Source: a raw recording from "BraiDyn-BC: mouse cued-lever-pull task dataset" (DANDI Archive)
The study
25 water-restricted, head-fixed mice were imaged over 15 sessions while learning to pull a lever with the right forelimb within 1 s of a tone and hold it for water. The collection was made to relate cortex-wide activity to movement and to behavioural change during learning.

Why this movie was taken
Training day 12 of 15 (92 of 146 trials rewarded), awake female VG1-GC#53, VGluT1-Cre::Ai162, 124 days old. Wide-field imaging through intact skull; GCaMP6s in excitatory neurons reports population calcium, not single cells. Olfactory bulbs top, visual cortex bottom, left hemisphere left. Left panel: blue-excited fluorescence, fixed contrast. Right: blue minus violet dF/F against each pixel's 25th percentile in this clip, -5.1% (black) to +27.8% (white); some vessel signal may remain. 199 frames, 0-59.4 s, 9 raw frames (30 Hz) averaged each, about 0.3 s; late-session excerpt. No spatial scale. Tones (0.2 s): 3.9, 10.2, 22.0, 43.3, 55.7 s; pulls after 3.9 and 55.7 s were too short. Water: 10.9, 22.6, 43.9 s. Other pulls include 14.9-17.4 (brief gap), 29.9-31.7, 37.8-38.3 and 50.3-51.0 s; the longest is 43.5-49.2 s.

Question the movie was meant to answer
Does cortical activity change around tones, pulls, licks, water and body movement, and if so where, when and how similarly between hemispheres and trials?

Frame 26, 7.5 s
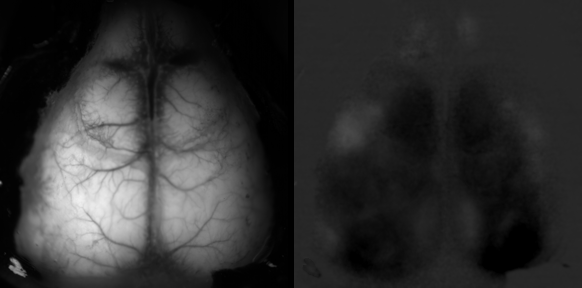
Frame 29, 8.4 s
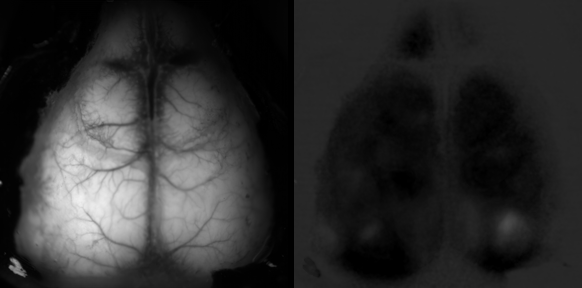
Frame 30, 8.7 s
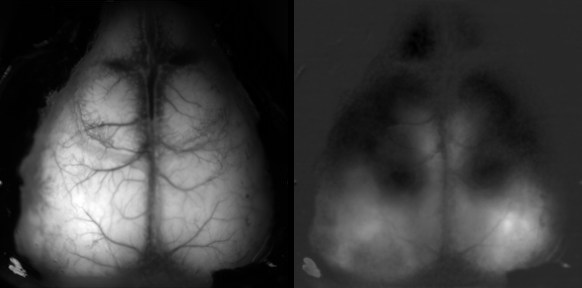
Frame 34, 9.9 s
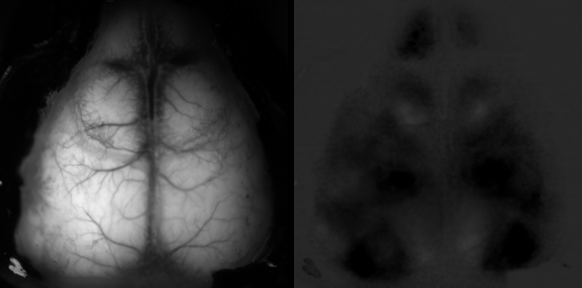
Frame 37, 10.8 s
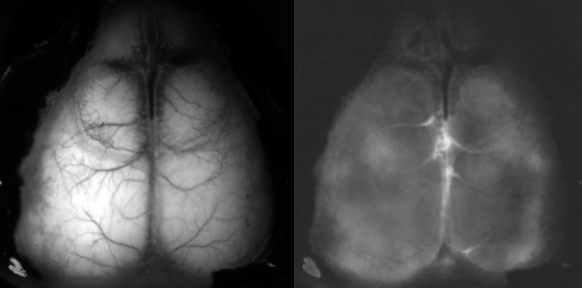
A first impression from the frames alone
A visual or posterior-midline burst precedes every tone in the clip by about 0.7-2.1 s. Seen: visual bursts at 1.8, 8.7, 21.0-21.3, 42.3 and 54.3 s come before the tones at 3.9, 10.2, 22.0, 43.3 and 55.7 s. In most, limb islands are quiet and little body movement is recorded. Similar visual activity also precedes the uncued pulls at 14.9, 29.9 and 37.8 s, but the 40.2 s burst has no tone for 3 s. Inference: the burst could be internally timed expectation, arousal in stillness, or a response to an unlisted rig event. If tones tend to be delivered after still periods, shared selection of stillness would explain it without anticipation. Five tones and frequent bursts make coincidence plausible.

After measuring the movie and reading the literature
Bursts before tones do not repeat beyond one clip
In one minute of one mouse's recording a brief flare of visual cortex came before all five tones, but in four other recordings only 11 of 22 tones had one, no more than chance, so there is no good evidence that the flares anticipate the tone.

First, what could not be tested: the full 146 trials, eye and face video, and rig logs. And one result goes against my reading: in this clip alone the bursts before tones are nominally above chance.

Visual cortex flares briefly in the roughly 2 s before 5 of 5 tones. The signal is in the raw fluorescence: at 1.8 s blue intensity rises 11% and 15% over left and right visual cortex while background, olfactory bulb and limb cortex do not jump and the image moves at most 0.1 pixel. The five are unequal. Two are large and spread to the midline, one is mainly right-sided, and two are weak enough to be lost at stricter thresholds, leaving 4/5 and 3/5.

The paper states that a tone comes after a random 3-4 s interval and that a pull adds another 3-4 s. I therefore compared windows before tones with windows before other moments at least 2.5 s after a pull. If pre-tone moments stay in the comparison, P is 0.16, 0.26 and 0.53 by threshold. If moments within 1 s of a tone are left out, it is 0.042, 0.046 and 0.22. The clip was chosen for this pattern, so other clips are the real test. There, 11 of 22 tones had a burst against 13.1 expected; in all five clips, 16 of 27 against 15.7. Artificial bursts added to three quarters of tones were always detected in the pooled test, to half in 5 of 8 runs, to a quarter in 2 of 8. A strong link is thus unlikely and a weak one is open.

Bursts also occur with no tone near, in a clip with nine of ten tones missed, and in rest without tones. Lags of about 0.25 to 2.5 s argue against a fixed cue. Chance overlap of frequent bursts with tones placed in pull-free gaps fits best. That stillness favours bursts is only a trend (35 against 29.5 expected, P=0.13).

The trigger of each burst is untested. Saccade-related input to V1 (PMC9534749) is a serious candidate. Epileptiform GCaMP events share the size and brevity but centre on antero-lateral cortex.

The nearest paper I opened, PMC6510533, shows strong bilateral ongoing activity while mice hold still before a trial; PMC7758730 and PMC10592480 are related. What would be new is the tone link alone, seen in one clip of one mouse and not repeated in four others.

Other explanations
1. Internally timed expectation (about 6%). For: 5/5 in this clip, P=0.02-0.05 by the fairer null at two thresholds. Against: 9/13 tones in the two engaged sessions of this mouse against 8.0 expected, P=0.40; 11/22 in the other clips. The added-burst test rules out only a strong link.
2. Eye or face movement as the trigger of individual bursts (about 30%; compatible with the best explanation). For: V1 responds to saccades without retinal input (PMC9534749); bursts last 1-3 frames at half height; some one-sided. Against: saccades there run at about 3 per minute, bursts here at roughly 9-12. Eye video not available: untested.
3. Light leak or unlisted rig event tied to trials (about 4%). For: resembles a flash response. Against: variable lag and hemispheric balance, bursts at rest, darkness and light shield, no pre-tone cue described. Rig log not available: untested.
4. Epileptiform GCaMP events (about 4%). For: brief, >10% dF/F, bilateral, 0.1-0.5 Hz. Against: reported events centre on antero-lateral cortex, are usually weak or absent in visual cortex, and were 0/7 in Slc17a7;Ai95 mice; no passage found on Ai162; no LFP here.
5. Movement or blood-flow artefact (about 3%). Against: raw blue rise, flat background, shift at most 0.1 px. For: the r=0.59 correlation with horizontal shift.

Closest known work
Nearest: PMC6510533 (opened): strong, largely bilateral voltage and calcium activity over dorsal cortex in the pre-stimulus interval while mice hold a wheel still, without eye movement or obvious body movement. Same: bilateral ongoing activity in enforced stillness before a trial event. Differs: visual task, quiet of at least 0.5 s, no claim of bursts before a tone. Left as new: only the tone claim, which did not repeat here.
PMC7758730 (opened): widefield low-frequency power in an enforced quiescent period, higher before misses; early movement delays the stimulus. Differs: 3-6 Hz, not measurable in 0.3 s bins.
PMC10592480 (opened): bilaterally symmetric fluctuations in quiet rest; emphasis on anterior lateral frontal cortex.
PMC8186564 (opened): anticipatory rise before trial onset, but in MOp and MOs.
PMC9534749 (opened): non-visual saccade input to V1. PMC5604087 (opened): epileptiform GCaMP events.

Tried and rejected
My first null included the pre-tone times and hid the main clip's nominal excess; I re-ran it without them. Mean pre-tone V1 maximum against eligible times: main 8.3 v 6.9 (P=0.22), day 7 9.6 v 10.1, day 8 13.4 v 13.6, other mouse 12.2 v 10.5 (P=0.24). Post-tone limb rise as positive control: detected in main and day 7 (P=0.0002 or less), not in day 8 or the other mouse (P=0.10, 0.08); it tests event alignment, not the burst detector, so added bursts were used for that. Stillness enrichment: P=0.28 in main, 0.13 pooled. Burst size against outcome not tested (n=5). ROIs hand-placed, not atlas-registered; no correction for several thresholds. No searches were left for one further query.

Could processing or excerpting make it? The flares are in the raw blue panel, so violet subtraction did not create them. Averaging to 0.3 s sets lag precision and hides faster structure. Excerpting could: one minute with 5 of 146 tones, noticed because all five matched.

